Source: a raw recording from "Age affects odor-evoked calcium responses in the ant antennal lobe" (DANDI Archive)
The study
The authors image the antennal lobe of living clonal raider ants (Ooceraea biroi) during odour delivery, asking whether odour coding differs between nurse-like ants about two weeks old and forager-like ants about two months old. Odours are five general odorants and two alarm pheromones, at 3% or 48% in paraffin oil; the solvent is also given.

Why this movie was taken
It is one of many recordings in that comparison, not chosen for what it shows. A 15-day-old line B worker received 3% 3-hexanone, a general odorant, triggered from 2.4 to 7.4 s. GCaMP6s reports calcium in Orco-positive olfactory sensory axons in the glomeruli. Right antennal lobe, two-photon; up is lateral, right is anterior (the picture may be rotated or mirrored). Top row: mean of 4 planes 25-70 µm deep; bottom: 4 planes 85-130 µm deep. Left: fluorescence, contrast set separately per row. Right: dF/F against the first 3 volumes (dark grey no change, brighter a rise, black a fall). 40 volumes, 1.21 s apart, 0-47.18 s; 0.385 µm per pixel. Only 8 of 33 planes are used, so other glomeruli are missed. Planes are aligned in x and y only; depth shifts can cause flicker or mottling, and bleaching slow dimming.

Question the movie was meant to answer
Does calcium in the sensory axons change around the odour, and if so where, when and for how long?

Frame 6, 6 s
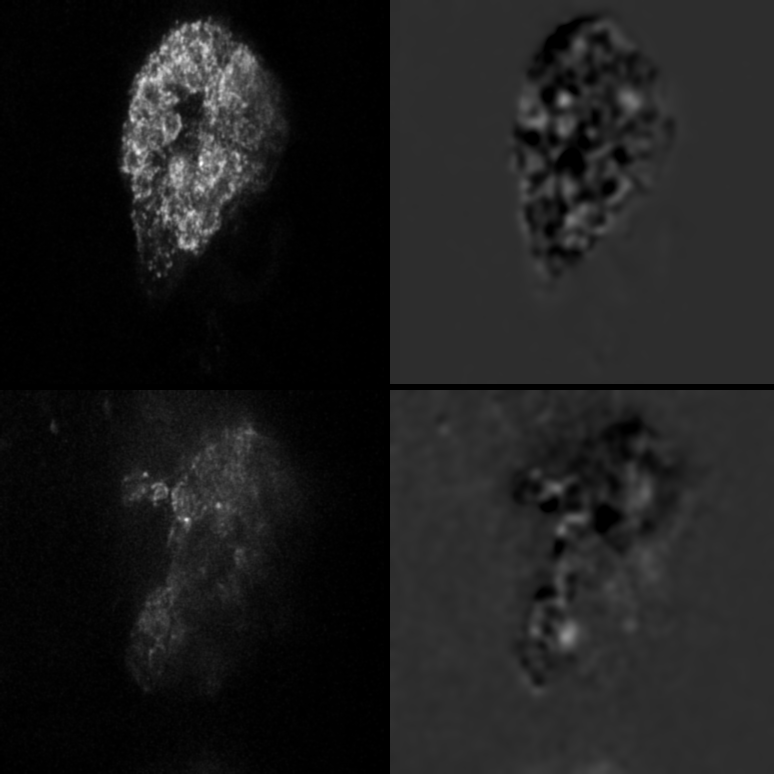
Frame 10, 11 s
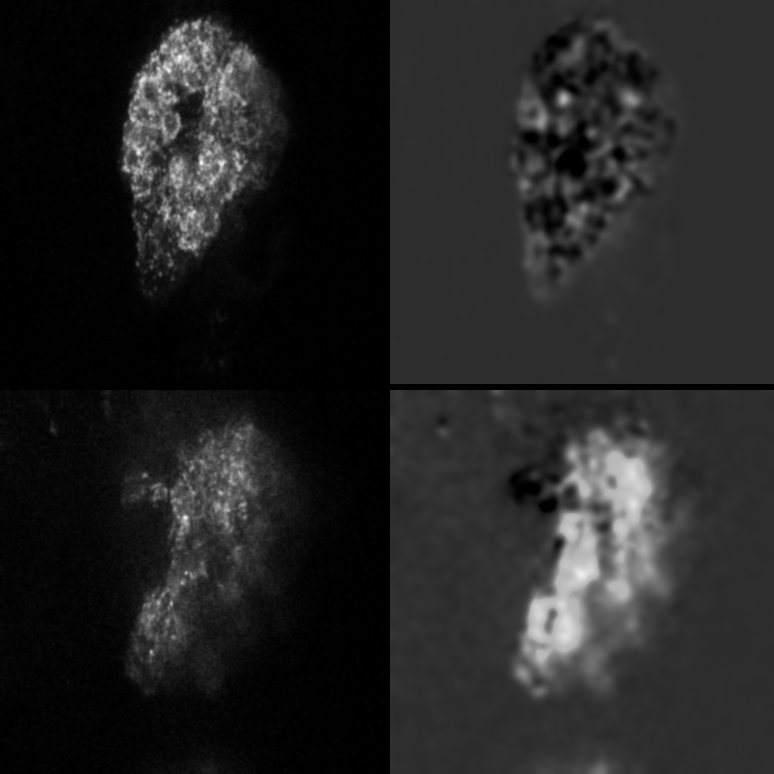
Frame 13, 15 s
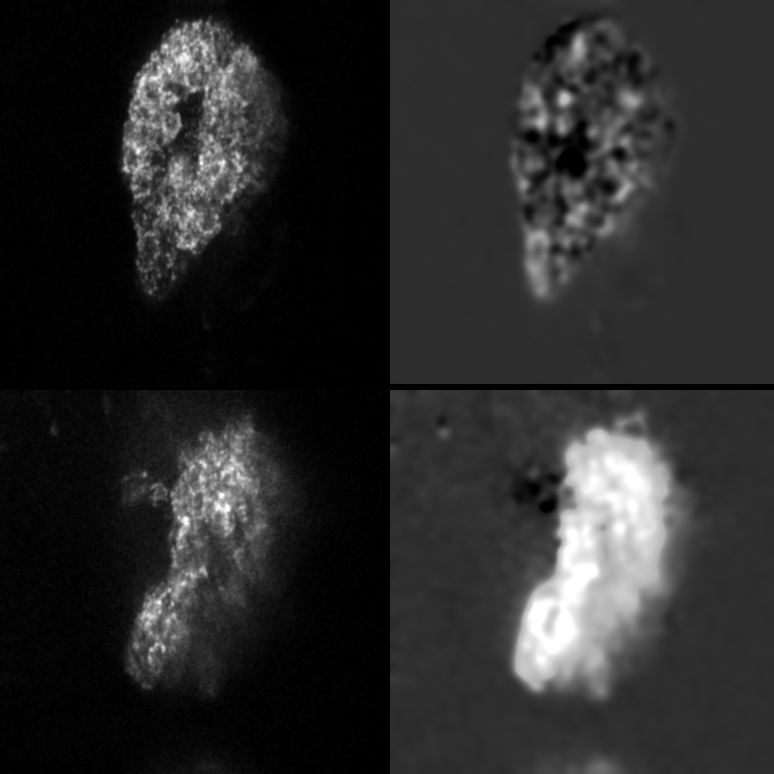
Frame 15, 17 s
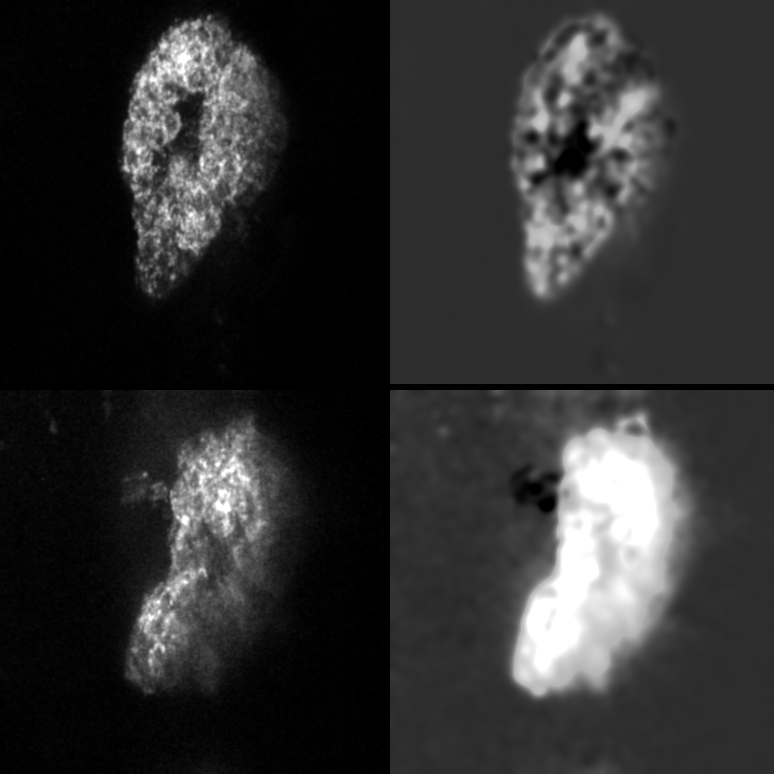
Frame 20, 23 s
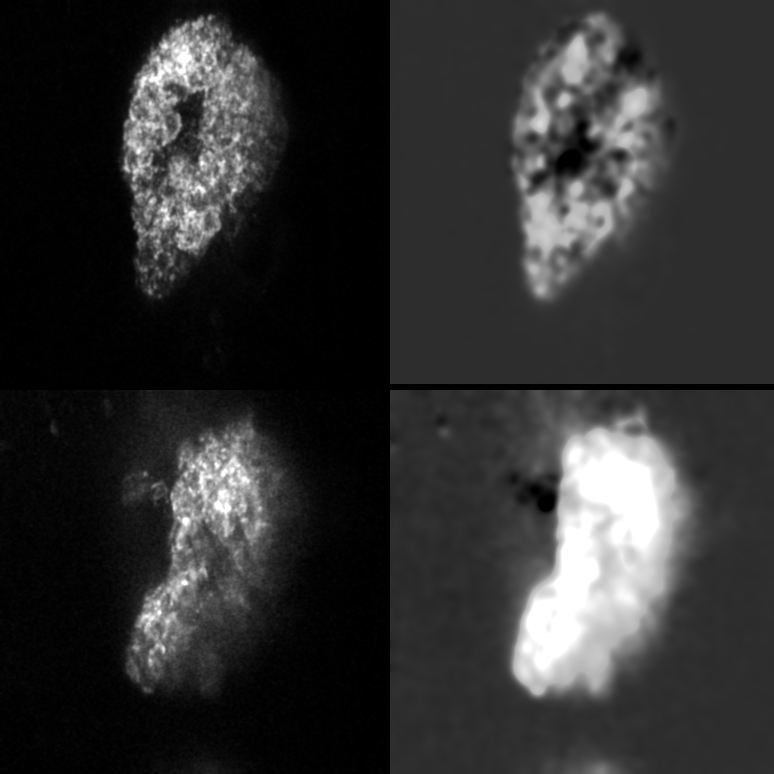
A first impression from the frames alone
Recruitment spreads from separate deep foci and reaches the shallow axons about 9-10 s later. Seen: small deep patches (beside the medial cluster, then anterior and central) enlarge and merge from 6 to 12 s. Shallow axons rise broadly only at 15-17 s, and much less. Odour reaching the antenna should drive all responsive axons nearly together, so an ordered spread suggests a local process moving through tissue. Inference: extracellular potassium or a spreading depolarisation, a phenomenon known in insect nervous tissue, could travel from deep to shallow. Slow movement of brightness through depth is the main rival.

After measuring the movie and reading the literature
Shallow smell response lags by only seconds
In one recording of one young ant, a smell raised calcium first in a few deep spots and then widely, but the shallow layer followed by about 1-3 seconds rather than 9-10, and no simple travelling front was found.

Two decisive tests could not be run: mapping onset in every plane after three-dimensional registration, and measuring potassium or voltage. What follows rests on one recording of one ant, with five others for comparison.

In this ant, 3-hexanone first raises calcium in separate deep patches, at about 6-7 s; they merge by 12-13 s, and the deep mean reaches 250% above baseline by 17 s. The shallow lobe follows, more weakly. A nearby deep cluster dims slightly, so this is not a gain change. Early deep patches also fill in during two of three other 3-hexanone movies. The large late shallow rise is in none of five, and neither other ant given 3-hexanone has shallow tissue lagging deep.

The reported 9-10 s delay does not hold. A depth-like jump at frame 6 lowers the shallow signal by about 6.5% and hides a weak rise that is visible by 11-13 s against later frames. Half-rise is about 2 s later than deep, the best shift of the rates is one volume, and mean traces in all three regions rise fastest together. A true lag of 1-3 s remains: more shallow than deep pixels steepen late, and some shallow tissue keeps climbing.

No simple front appears. Position explains about a tenth of deep onset variance, while the test recovers synthetic planar fronts. Irregular spread is not excluded; onset rises weakly with distance from the foci, by a partly circular test.

The preferred cause, graded recruitment, is inferred. Against it, onset depends little on peak size, and shallow signal is higher on the fall than on the rise, strongly so at the tip. The likeness of early maps across trials may include a shared jump. Why calcium climbs until 17 s is unknown.

Averaging could have shaped the pattern. Four planes, 15 um apart, are pooled per row, so a front in depth cannot be told from two groups of glomeruli responding at different times; the tip may mix tissue entering the slab. Planes are aligned in x and y only, and scan order could add about 0.4 s.

Locust spreading depression moves at about 40 um/s, compatible with the lag, but nothing here measures it. The source paper reports broad 3-hexanone responses at 48% and averages frames 9-14. Only the order within one 3% trial is left as new, so the score is low.

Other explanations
(1) Second lobe-wide drive or odour re-exposure near 14-17 s. For: mean traces steepen together. Against: deep growth accelerates smoothly, with no separate step. About 15%, untested.
(2) Depth movement as main cause of the late shallow rise. For: frame-6 jump, mottling, large tip hysteresis. Against: texture is stable at frames 13-16 (0.91-0.96), and the same ant's heptanol trial, with comparable jumps, has a shallow body within about -8% to +4%. About 10%; it does distort onset and may contribute at the tip.
(3) Potassium or spreading depolarisation. For: broad slow rise, residual lag, weak distance effect; locust waves at 2.4 mm/min (40 um/s) would cross the 60 um between slab centres in about 1.5 s. Against: no planar front, graded growth, a silent cluster beside strong tissue. About 5%, untested.
(4) Scan order: slab centres are 12 of 33 planes apart, about 0.44 s within a volume by calculation; uncorrected, sign unknown; can make part of the lag, not all of a 2-3 s lag.
Remaining 10%: other causes.

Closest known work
Nearest: PMC11265976 (opened): same dataset, broad 3-hexanone responses in young ants, stated for 48%. Left as new: only the within-trial order and slow climb in one 3% trial.
PMC3474990 (opened, passages): honeybee antennal lobe recruits more glomeruli as concentration rises; across concentrations, not within a trial.
PMC5960692 (opened, passages): Drosophila sensory axons can respond beyond odour offset; no depth order.
PMC6581506 (opened, passages): sustained Drosophila sensory-axon calcium; long stimuli.
PMC2137934 (opened, passages): locust potassium surges at 2.4 mm/min under stress or potassium injection, not odour.
PMC6397951 (not opened; search opening only): glomerulus-specific onset latencies in mouse olfactory bulb.

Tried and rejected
Share of variance in one time course (0.996 deep): dropped, because a synthetic 8 s front still gave 0.985. Fixed +15% threshold maps: biased by amplitude and the frame-6 jump. Distance from foci: partly circular. Trial order of the two 3-hexanone recordings was not found. Heptanol tip and deep values were cut off in a check and are not used.

